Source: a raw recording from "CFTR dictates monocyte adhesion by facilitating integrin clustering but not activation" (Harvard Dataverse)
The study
The authors ask how the chloride channel CFTR, mutated in cystic fibrosis, affects monocyte adhesion and the integrins involved. Flow-chamber movies were recorded on three days, with or without the chemokine CCL2 and with 0, 10 or 50 µM CFTR inhibitor.

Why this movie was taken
It is one field of many, in the condition 10 µM CFTR inhibitor (compound and timing not recorded) without CCL2 (inferred from the folder label). 'Rolling' names the assay, not what each cell does. Monocyte source is not recorded for this assay; other folders use human blood monocytes. The paper describes a chamber coated with P-selectin and ICAM-1. Greyscale is transmitted light with DIC-like relief; nothing is fluorescently labelled, so integrins cannot be seen. Flow runs right to left (inferred from motion); shear stress and time since perfusion began are unknown. Dark bands at an edge appear to be channel walls. About 0.97 µm per pixel (inferred), so about 0.5 mm across. 200 frames, 0.3 s apart, 0 to 59.7 s: every third raw frame, without registration or shading correction, so motion between shown frames is missed. Cell density differs between fields.

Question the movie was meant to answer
How do monocytes treated with CFTR inhibitor, without CCL2, behave on the coated surface under flow?

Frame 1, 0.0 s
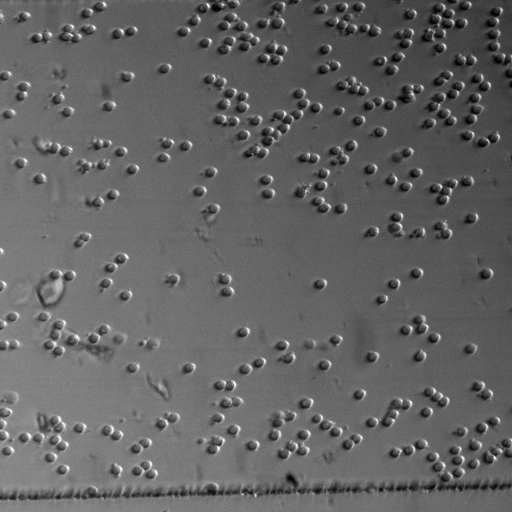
Monocytes from the flow are meeting a surface that mimics inflamed endothelium, coated, according to the paper, with P-selectin and ICAM-1. In leukocytes generally, PSGL-1 on microvilli binds P-selectin through fast, short-lived bonds, so a cell slows and rolls as bonds form ahead and break behind. Integrins, LFA-1 and Mac-1 for ICAM-1, hold it firmly only once they shift to high affinity. Chemokines such as CCL2 are the usual trigger, but P-selectin binding can itself activate these integrins in neutrophils, locally in under a second and cell-wide within a minute or two (PMC9692129). Here CCL2 is absent and CFTR is inhibited at 10 µM, so the test is whether the cells keep rolling, detach, or arrest without chemokine.

The surface already carries nearly 300 cells, so capture began before this frame or the cells settled earlier. Nearly all are round, about 11 µm across, with no flattened lamellae, so they have not visibly spread. They are most crowded upstream and sparse along a middle strip, and many touch in pairs or short chains, perhaps because held cells catch passing ones. Small granular bodies on some cells could be platelets or blebs. A few blurred cells probably lie above the focal plane. One frame cannot separate rolling from arrest; displacement between frames will.

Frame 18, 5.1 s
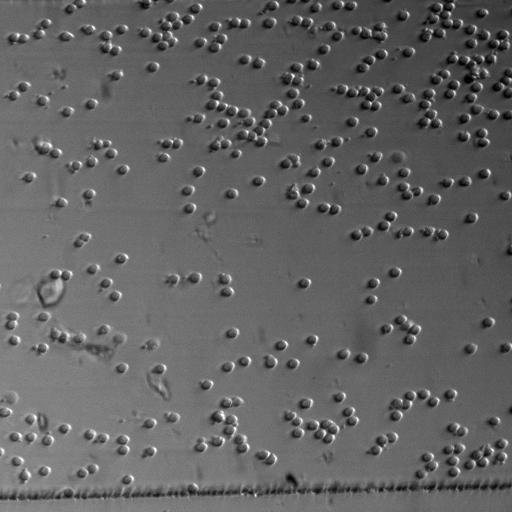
Most monocytes are rolling. Individual cells creep downstream with the flow, commonly 10–20 µm in 5.1 s, or roughly 2–4 µm/s, far too slow for cells carried freely. This fits P-selectin bonds with PSGL-1 breaking at the rear as new ones form in front, though the receptors are unseen and rotation is hard to follow. Speeds differ between neighbours, so chains regroup and many contacts look like passing encounters.

A minority stay put, singly and in pairs scattered among rollers. These could be held by integrin on ICAM-1 without CCL2, by denser P-selectin, or by nonspecific sticking; five seconds cannot distinguish a pause from firm arrest. One cell appears just downstream of a stationary pair around 2.4 s, then rolls slowly, consistent with cell-assisted capture. All remain round, with no visible spreading. Some blurred bodies do not move, so those are probably fixed out of focus rather than drifting in the stream. Without an untreated field, none of this can be assigned to CFTR inhibition.

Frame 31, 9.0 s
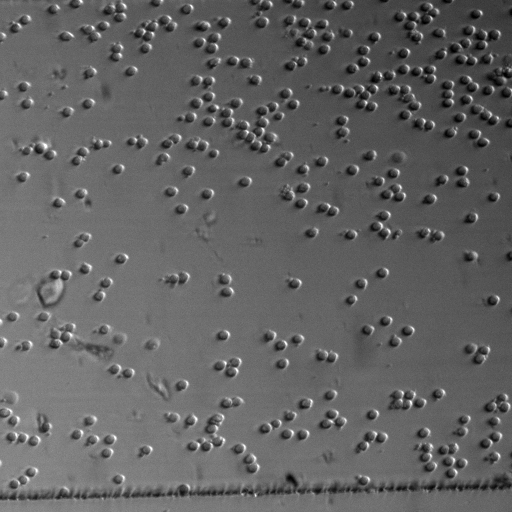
Most monocytes keep rolling, and the finer steps show that they do so unevenly. One cell that entered from upstream advances about 20 µm between 6.3 and 7.2 s, then slows to roughly 6 µm/s, while three nearby cells move at about 3–5 µm/s over the whole interval. Such bursts would follow when several selectin bonds break before new ones form.

Capture also fails: an isolated cell crawls about 13 µm, then is gone from its track by 7.8 s, probably released into the stream, though a fast skip is possible. Elsewhere a faster cell catches its downstream neighbour and the two then roll on side by side, so contact can persist for at least a second without stopping either.

A minority, including one mid-field pair, still has not moved, making a brief pause less likely for these. They stay round, so firm holding without spreading remains possible, but integrin involvement is unproven.

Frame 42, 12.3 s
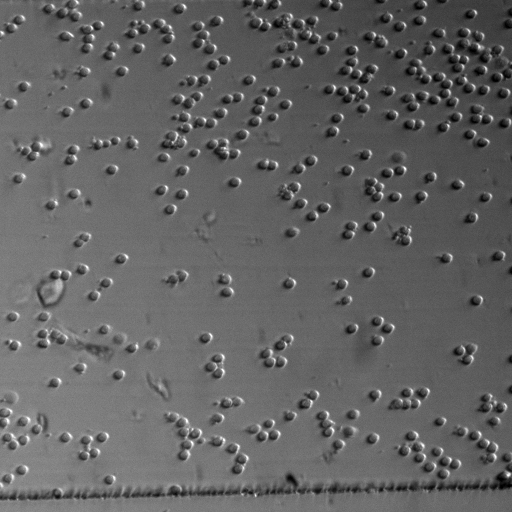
Rolling is still the main behaviour, but single monocytes now show stop-and-go motion. One cell sits almost still just upstream of a held neighbour until 10.8 s, then swings around it by 11.4 s, covering about 20 µm, and rolls on beyond it at only about 5 µm/s while the neighbour stays put. A short failure of its few load-bearing bonds, followed by quick re-tethering, probably explains this. A pause of about 2 s therefore need not mean integrin arrest.

Some stops happen at obstacles. Two cells rolling in from upstream reach a stationary granular body by 10.2 s, then stay clustered there with little further movement. The body may be platelet or cell debris, which could trap them mechanically or offer adhesive ligand; its identity is unknown.

The mid-field pair has now held for 12.3 s without visible spreading. This makes sustained adhesion more likely for that pair, but does not show whether integrins hold it.

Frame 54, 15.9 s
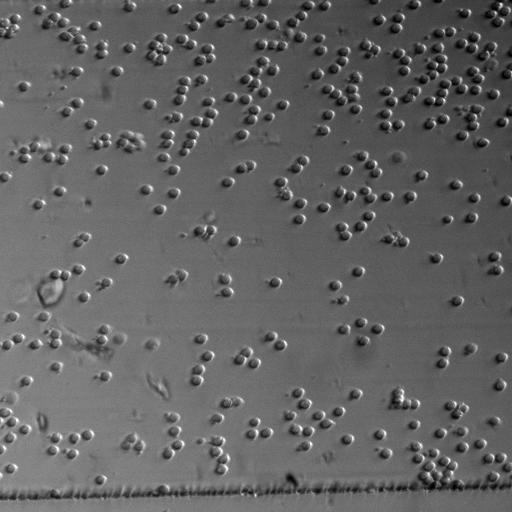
Monocytes here also move as linked groups, which are less steady than single rollers. Upstream near the lower wall, a compact group shifts slowly until about 14 s, then has travelled roughly 50 µm by 15.9 s as its cells rearrange. A larger cluster farther downstream stays put until about 15.3 s; most of it then appears blurred about 50 µm along by 15.9 s, as if it let go abruptly, while some cells remain behind. A group probably catches more drag than its few surface-bound cells can resist, so losing some bonds overloads the rest; the bonds themselves are unseen.

Obstacles also gather cells. By 14.1 s monocytes have collected on a fixed debris patch that was empty at 12.9 s, and two remain, supporting the earlier trapping idea. In a lower row of three held cells, neighbours roll past and then pile up at the downstream end.

The mid-field pair has now held for 15.9 s and stays round, so its adhesion outlasts the pauses seen so far, though integrin involvement is still unproven.

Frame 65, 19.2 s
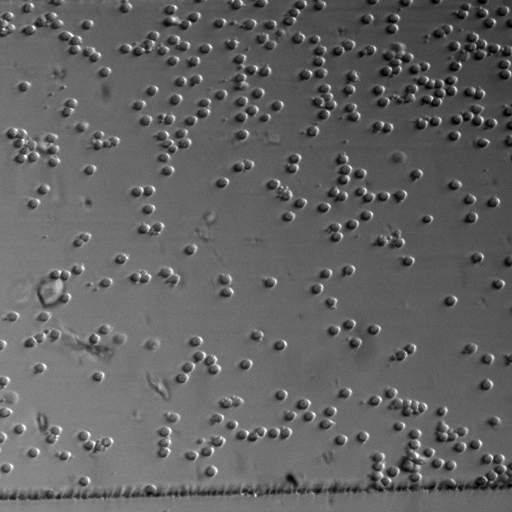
Clusters here are temporary: they let go, jump downstream and re-attach, often where other monocytes are held. The compact cluster that broke loose near 15.3 s splits: a few cells stay on a small debris-bearing row, while the rest run on into cells gathered around a debris patch farther downstream and by 19.2 s have come apart into a loose array there. Its cells may be catching on the surface, the debris or their neighbours; leukocytes can tether to each other through PSGL-1 and L-selectin, but neither is visible here.

Near the lower wall, part of a crowded group stretches, tears away and settles again by 18.0 s, while a small upstream group runs into the back of a held row by 17.4 s. Debris trapping also reverses: a pair beside a mid-field patch leaves it, jumping about 25 µm within 0.3 s and covering about 40 µm by 17.1 s, then slows to a few µm/s by 19.2 s. So even these longer holds can fail under drag.

Single cells mostly keep rolling slowly. The mid-field pair remains round and in place at 19.2 s, still without evidence that integrins hold it.

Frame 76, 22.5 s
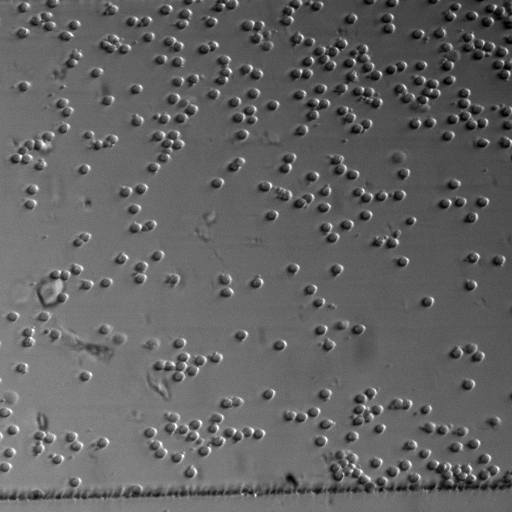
Clusters are handing monocytes downstream in steps: a group fails, jumps, and catches where other cells already sit. Near the lower wall, a small upstream group leaves its place and streaks past at 19.8 s, and what are probably the same cells are sharp again by 20.1 s, forming a linked row about 90 µm along by 20.4 s. The row then meets a neighbouring group, but part of it is gone by 21.9 s, and an array farther downstream has gained cells by 22.5 s. Along the wall, another group hits a held column, pulls it along, then slows as a compact cluster. Cells can therefore act as both anchor and added load, probably by sharing drag across few bonds.

Single cells mostly roll at about 1–4 µm/s, some with brief skips. One rolls away from a small body that stays on the surface, perhaps a platelet or membrane fragment.

The mid-field pair, still round, and a few scattered single cells hold. Their firm attachment survives nearby traffic, but its molecular basis remains unknown.

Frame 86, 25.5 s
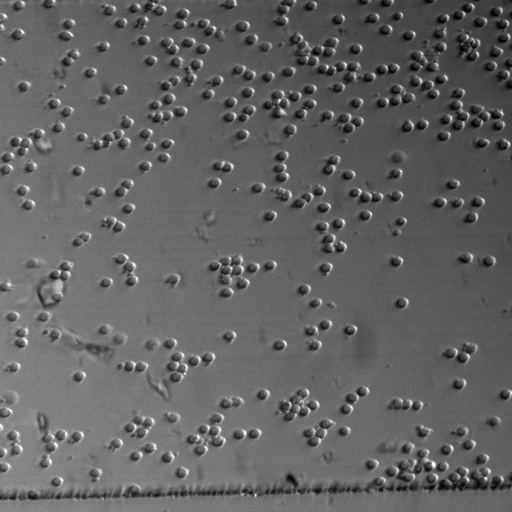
The mid-field pair now anchors other monocytes. Between 23.4 and 24.0 s several cells arrive in a compact group and lodge against its upper side, yet the pair stays in place and round through 25.5 s. It therefore withstands whatever drag its neighbours pass on, or the newcomers bear their own load through the surface. Either way its attachment outlasts most clusters here, but integrins remain one possibility beside dense P-selectin or nonspecific sticking. The newcomers' route is only partly seen, as a blur just upstream at 23.7 s.

Elsewhere groups again fail and re-catch. A debris-associated group slips about 40 µm and lodges below held cells by 24.0 s, leaving a small body behind. Near the lower wall, one group slides about 50 µm into a row of three and compacts with it. The compact cluster along the wall that had slowed breaks away, moving at roughly 200 µm/s by 23.1 s, and is gone from there by 23.4 s except for one cell caught on a fixed body at the wall, so it had not arrested.

Single cells mostly keep rolling at a few µm/s; a few remain held without visible spreading.

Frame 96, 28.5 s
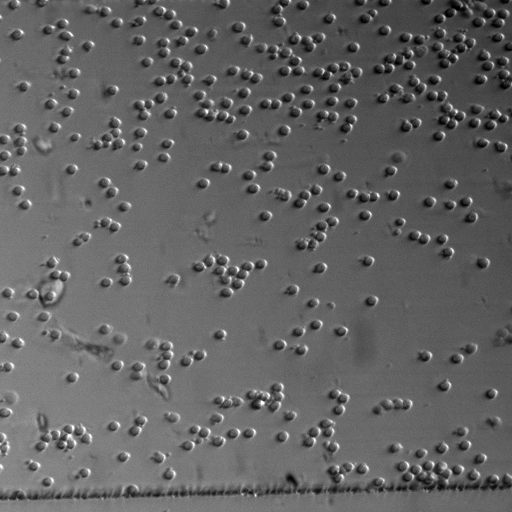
Monocyte clusters shed load unevenly: weakly held cells give way while firmly held members stay. Next to the mid-field pair, the upper newcomers shift about 15 µm downstream and open from a compact group into a loose array, while the pair stays round and in place. This favours the earlier idea that the newcomers bear drag through their own surface bonds. Another cell lodges there by 27.0 s.

A compact cluster nearer the lower wall shows the same inequality. After 26.4 s it rearranges, one cell blurring as if lifted, and creeps into a held chain downstream, while a cell at its lower edge appears to stay behind. Local ligand density or differing integrin activity could explain this; neither is visible. Farther downstream, part of another group leaves after 27.0 s and compacts against held cells roughly 50 µm along by 28.5 s.

A short chain appears in the sparse middle strip by 27.6 s, so capture continues there without an obvious fixed anchor. Single cells still roll, most at about 1–4 µm/s and only a few above 10 µm/s, without visible spreading.

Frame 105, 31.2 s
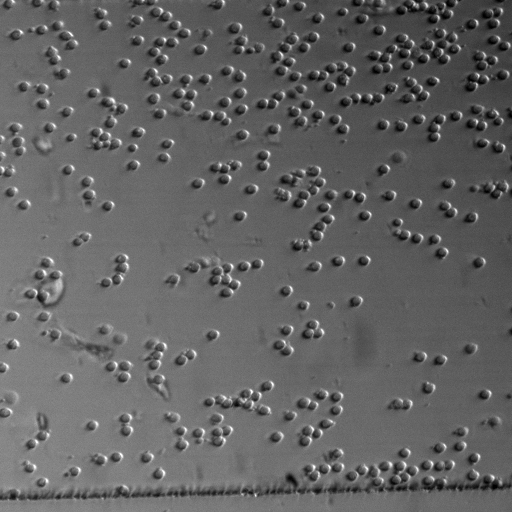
Group adhesion now fails outright as well as partly. Near the lower wall, a downstream cluster of about nine monocytes is still held at 29.4 s and most of it is blurred and moving at 30.0 s. About four cells are briefly caught at its leading edge at 30.3 s, beside a fixed granular body, and by 30.6 s these are strung out downstream, leaving one or two. The loss within about a second suggests cooperative bond failure, the load passing quickly to the remaining tethers. In a mid-field cluster the upper cells blur at 31.2 s while the lower ones stay sharp and in place, so the weaker part is probably letting go.

Capture partly offsets these losses. By 29.4 s two cells have joined a slow roller in the middle strip, and the triplet then barely moves for 1.8 s. Farther up, several cells arrive between 30.6 and 31.2 s around an unmoved pair, too recently to call arrested.

Single cells roll mostly at about 1–3 µm/s, and a few others hold, still round. Nothing here shows integrin-mediated arrest.

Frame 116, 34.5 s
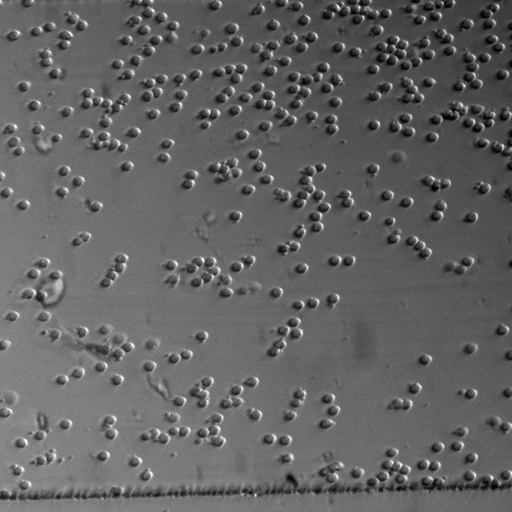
Monocyte groups are exchanging members rather than arresting. The blurred upper cells of the mid-field cluster did not let go, as I had suggested: by 31.8 s about four sharp cells sit compactly at its downstream side, then spread into a loose array that holds to 34.5 s. More cells blur into its upstream edge at the end.

The middle-strip triplet's stop proves to be a pause. It jumps about 10–15 µm by 31.8 s, meets slower neighbours, loses one cell by 33.0 s, and the remaining chain creeps at only a few µm/s. Contact probably adds surface-bound cells to share the load.

Attachment to debris fails again: cells leave an elongated body and the column beside it by 33.0 s, and some apparently catch on the streaked patch downstream, while one column cell stays. Toward the lower wall, a cell joins a slow roller by 32.4 s and is gone by 33.9 s, and a large cluster compacts, then splits. Such short lifetimes suit selectin-like bonds better than firm integrin adhesion, though neither is visible.

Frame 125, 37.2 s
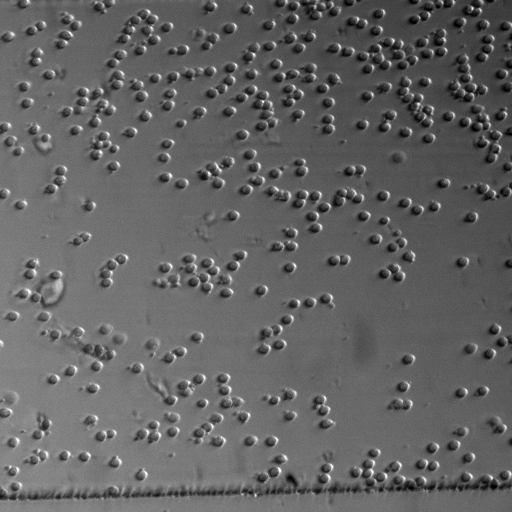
Monocyte groups again fail, skip and re-catch within about a second, and their new holds form mainly where other cells already sit. A loose group breaks up after 34.8 s; what are probably two of its cells reappear about 50 µm downstream by 35.4 s, beside a loose row of four that stays through 37.2 s. Below it, a row of three slows until 35.4 s, then most of it is swept up in a blurred group by 36.0 s. One cell stays behind, while others stop about 50 µm along by 36.6 s. This supports unequal tethering within groups, probably through differing bond numbers.

Failure also spreads through a standing column: several cells peel away by 36.3 s and lodge at a fixed granular body, but others hold.

One slow roller seems joined by a thin strand to a small body behind it. This could be a drag-sharing membrane tether, or debris. The mid-field pair stays round and in place; integrin involvement remains unproven.

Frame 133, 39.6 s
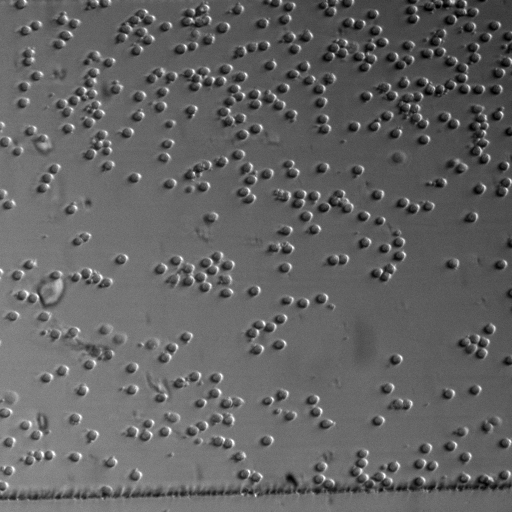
Monocyte groups still alternate short skips with slow adhesion, and the two phases differ sharply in speed. In the crowded upper half, a trio just above the middle strip blurs at 37.5 s and is probably the one that reappears about 30 µm downstream by 38.1 s; it then creeps at only about 2 µm/s. The new hold forms within the sampling gap, which suits fast selectin re-tethering better than slow integrin strengthening, though neither is visible.

A short column upstream of a large granular body loses its lower cells by 37.5 s. They lodge in a row beside the body, while the top cell stays, again suggesting unequal tethering. In the sparse strip upstream, arriving cells pack around a slow roller into a cluster of about six by 39.6 s.

Debris does not always trap: one cell slows from about 14 to 7 µm/s as it reaches a patch but keeps rolling. The mid-field pair still holds without visible spreading.

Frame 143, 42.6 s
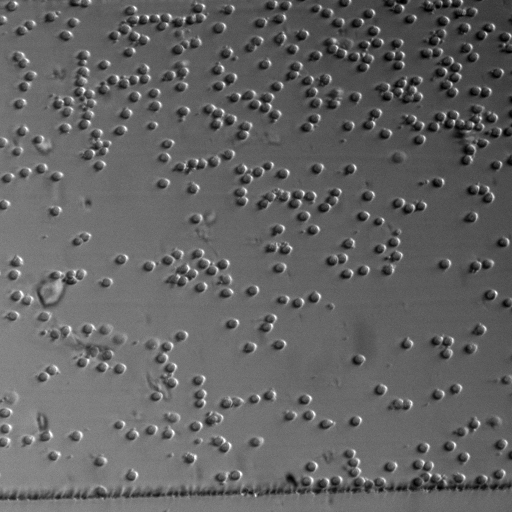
Contact again makes the monocytes' hold unstable, while separated cells keep rolling. In the sparse strip, the cluster of about six stays compact until 40.5 s, then opens by 41.1 s. One member streaks off, passing a single roller more than 100 µm downstream at 41.7 s, and is not seen nearby afterwards; another stops about 55 µm along, others advance 10–30 µm, and one does not move at all. This probably reflects unequal bond numbers: the cells packed together without becoming a firm unit.

In the crowded upstream part, a standing column loses its middle by 40.5 s. A dense group then comes in from upstream and blurs against the remnant at 42.6 s, too recently to call captured. Downstream, a chain breaks up: about four cells skip roughly 20 µm by 41.4 s, slow, then blur again by 42.6 s, so that re-tethering lasted about a second.

One nearly stationary cell carries a small body on its downstream side. If this is the strand noted at 37.2 s, a drag-sharing tether is unlikely, since it should pull from upstream; a bleb or platelet fits better. A few isolated pairs still hold, round and unspread.

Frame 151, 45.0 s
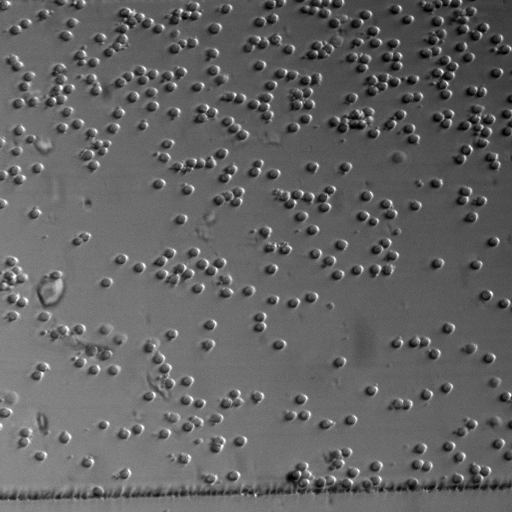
Collision with held monocytes slows a moving group without securing it. The dense group that hit the upstream remnant becomes sharper by 42.9 s and creeps on at about 25 µm/s. It then tears free after 43.8 s, blurring as it covers roughly 50 µm in 0.6 s. By 45.0 s it is compact and slower, though not arrested, about 90 µm from where it stood. It apparently sweeps up a pair on the way and sheds other cells, while three near its starting point stay. A piled-up group probably reaches into faster flow and loads its few surface-bound members until their bonds fail.

Elsewhere, a standing column survives to 42.9 s, then breaks by 43.5 s into loose groups about 20 µm downstream. Cells beside the large granular body pass over or around it by 44.1 s and appear to join a cluster beyond, while one stays on it, so that obstacle delays cells rather than capturing them.

A few isolated pairs and single cells hold, still round; integrin involvement remains unproven.

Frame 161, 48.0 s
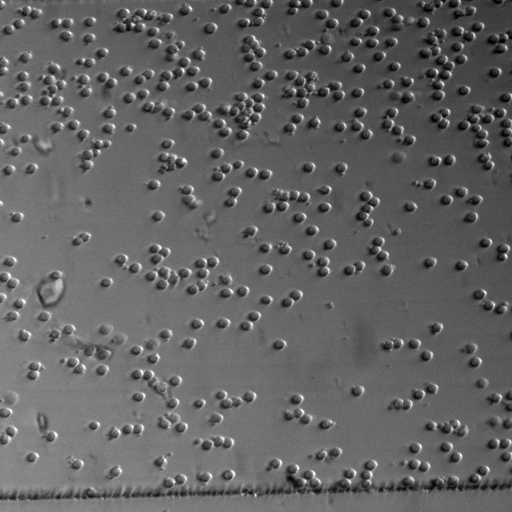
The dense monocyte group confirms that it had not arrested: it advances by repeated slips, covering about 105 µm in 3 s. It moves at about 40 µm/s at first, jumps about 25 µm by 45.9 s, then nearly stops against a standing column by 46.5 s. It blurs again at 47.4 s, and by 48.0 s lies compact about 45 µm on, against a held row, while the column's upper cells stay. Those cells brake the group but do not keep it, probably because contact shares drag until the group's own tethers fail.

Smaller groups show both sides of contact. A chain shortens into a compact cluster as its upstream cells catch up with slower leaders, whereas another foursome splits: its two leading cells run about 35 µm into a single roller and one is blurring at 48.0 s, while the rear pair creeps on.

Single cells roll mostly at about 1–3 µm/s, the fastest tenth at about 5 µm/s or more. A minority, including an isolated pair, hold without visible spreading, which alone cannot establish integrin-mediated arrest.

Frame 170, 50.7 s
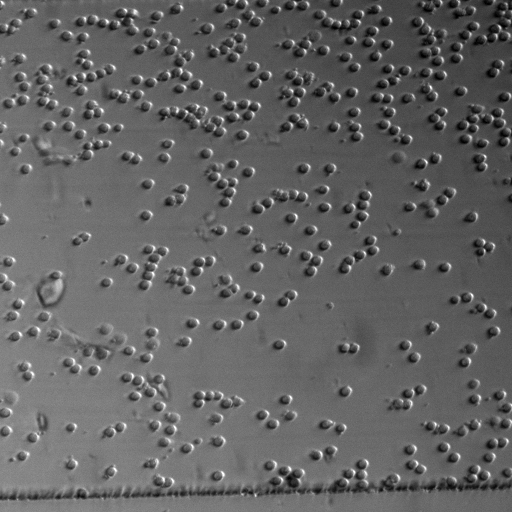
Monocyte clusters are coming apart because their members are held unequally. Above the sparse strip, a group of about five packs tightly by 48.6 s, then blurs forward about 30 µm by 48.9 s, dropping one cell that stays put through 50.7 s. The rest creep for over a second, then split again: a pair remains while the leaders streak roughly 55 µm farther, blurred beside debris. Packing just before release probably raises drag on too few tethers.

The dense group shows the other outcome. It slides along the held row and strings out into a chain whose front barely advances after 50.4 s. Spreading along the surface probably lets more cells form their own bonds, but this is too recent to call arrest.

One cell apparently skips ahead and lodges by 50.7 s between a small cluster and a downstream pair. A sparse-strip pair moves in spurts, averaging 16 µm/s, against 3–4 µm/s for the single cell it leaves behind. A few round cells and an isolated pair hold, mechanism unproven.

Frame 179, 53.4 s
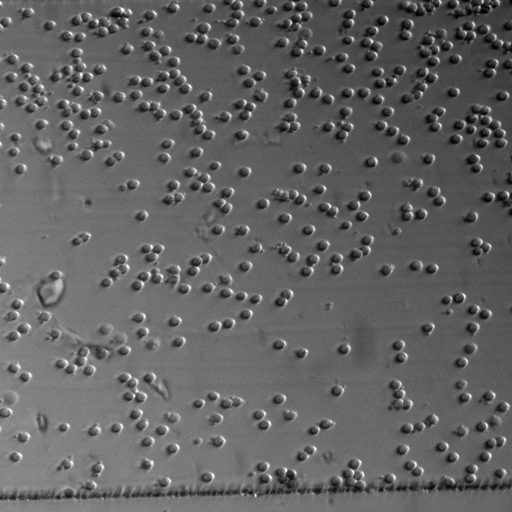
The dense group confirms that spreading out did not secure it. Its monocytes pile up and blur again at 51.0 s, string out by 51.6 s, and part tears away as a streak at 52.2 s. About six stay behind as a chain that creeps on without breaking again by 53.4 s. The group was probably tethered unevenly, so release of the overloaded members left a lighter, better-held remainder.

A standing group just above mid-field splits the same way. Its upper cells have slipped downstream as a foursome by 52.2 s and then creep at only about 3 µm/s, while a pair holds upstream and another cell lodges against it.

The sparse-strip pair comes apart too: one partner has run about 35 µm by 52.2 s, then slows to roughly 5 µm/s, while the other rolls at about 3 µm/s throughout. This favours fluctuating bond numbers in individual cells over any lasting bond between them. A nearby single cell and an isolated pair still hold, round and unspread, so integrin involvement remains unproven.

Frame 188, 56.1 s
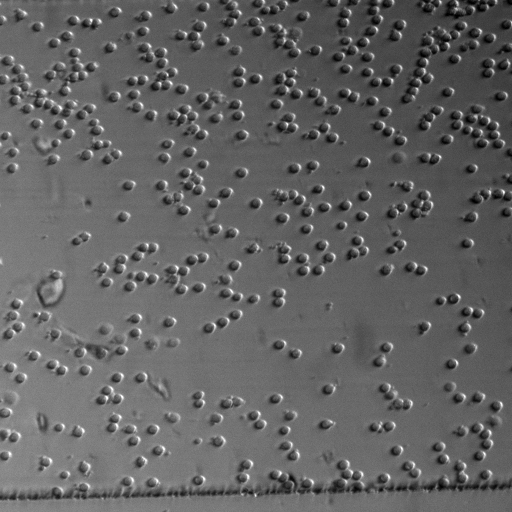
The monocytes are transferring downstream one at a time, as weakly held members leave small groups and are caught near other cells. A trio at the upper edge of the sparse strip rolls about 15 µm by 54.0 s, then loses a member, which probably is the cell that appears about 55 µm downstream by 54.3 s, below a small fixed body. It then rolls at only about 4 µm/s. A second member makes a similar jump by 56.1 s and stops beside it, leaving one behind. Just above, one of a pair skips about 30 µm by 55.2 s and lodges against a nearly stationary cell.

Such rapid re-tethering fits selectin bonds, helped perhaps by disturbed flow or contact around cells already there; neither can be seen.

Another pair is joined by 54.0 s, and the cluster stretches, then repacks against slower cells by 56.1 s while still advancing. A large upstream group creeps at only about 1 µm/s, and an isolated pair downstream stays fixed and round, its adhesion mechanism still unproven.

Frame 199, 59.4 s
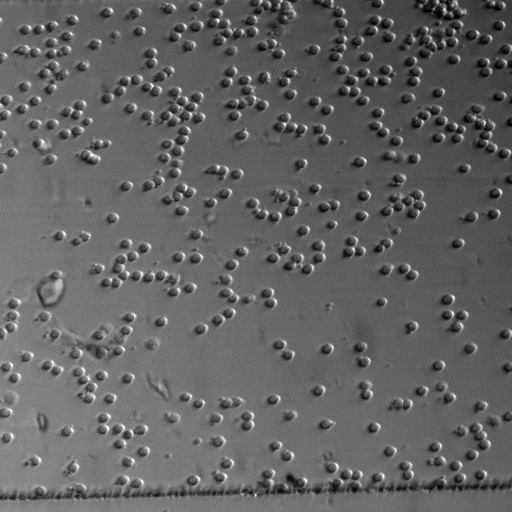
Most monocytes are still rolling or skipping rather than arresting as the recording nears its end, yet the surface is filling: it now carries about a quarter more cells than at 0 s, so capture has outpaced release. The pair formed below the small fixed body stays together, rolling at about 4 µm/s. Another pair, passing a mid-field patch, does not last: it blurs at 56.7 s, reappears about 25 µm downstream by 57.3 s, and has lost one cell by 58.2 s. The lost cell may be the one that then appears beside the isolated downstream pair and passes beyond it; that pair, still round, does not shift.

Above the sparse strip, cells arriving in a blurred group lodge against a slow cluster by 57.3 s, and neighbours below align into a chain that creeps at a few µm/s. A cell skips about 50 µm by 58.2 s, meets a slow roller and slides past it.

Fast release and re-tethering suit selectin bonds. Over this minute a minority hold without CCL2, unspread; only controls or integrin blockade could show whether integrins or CFTR inhibition matter.

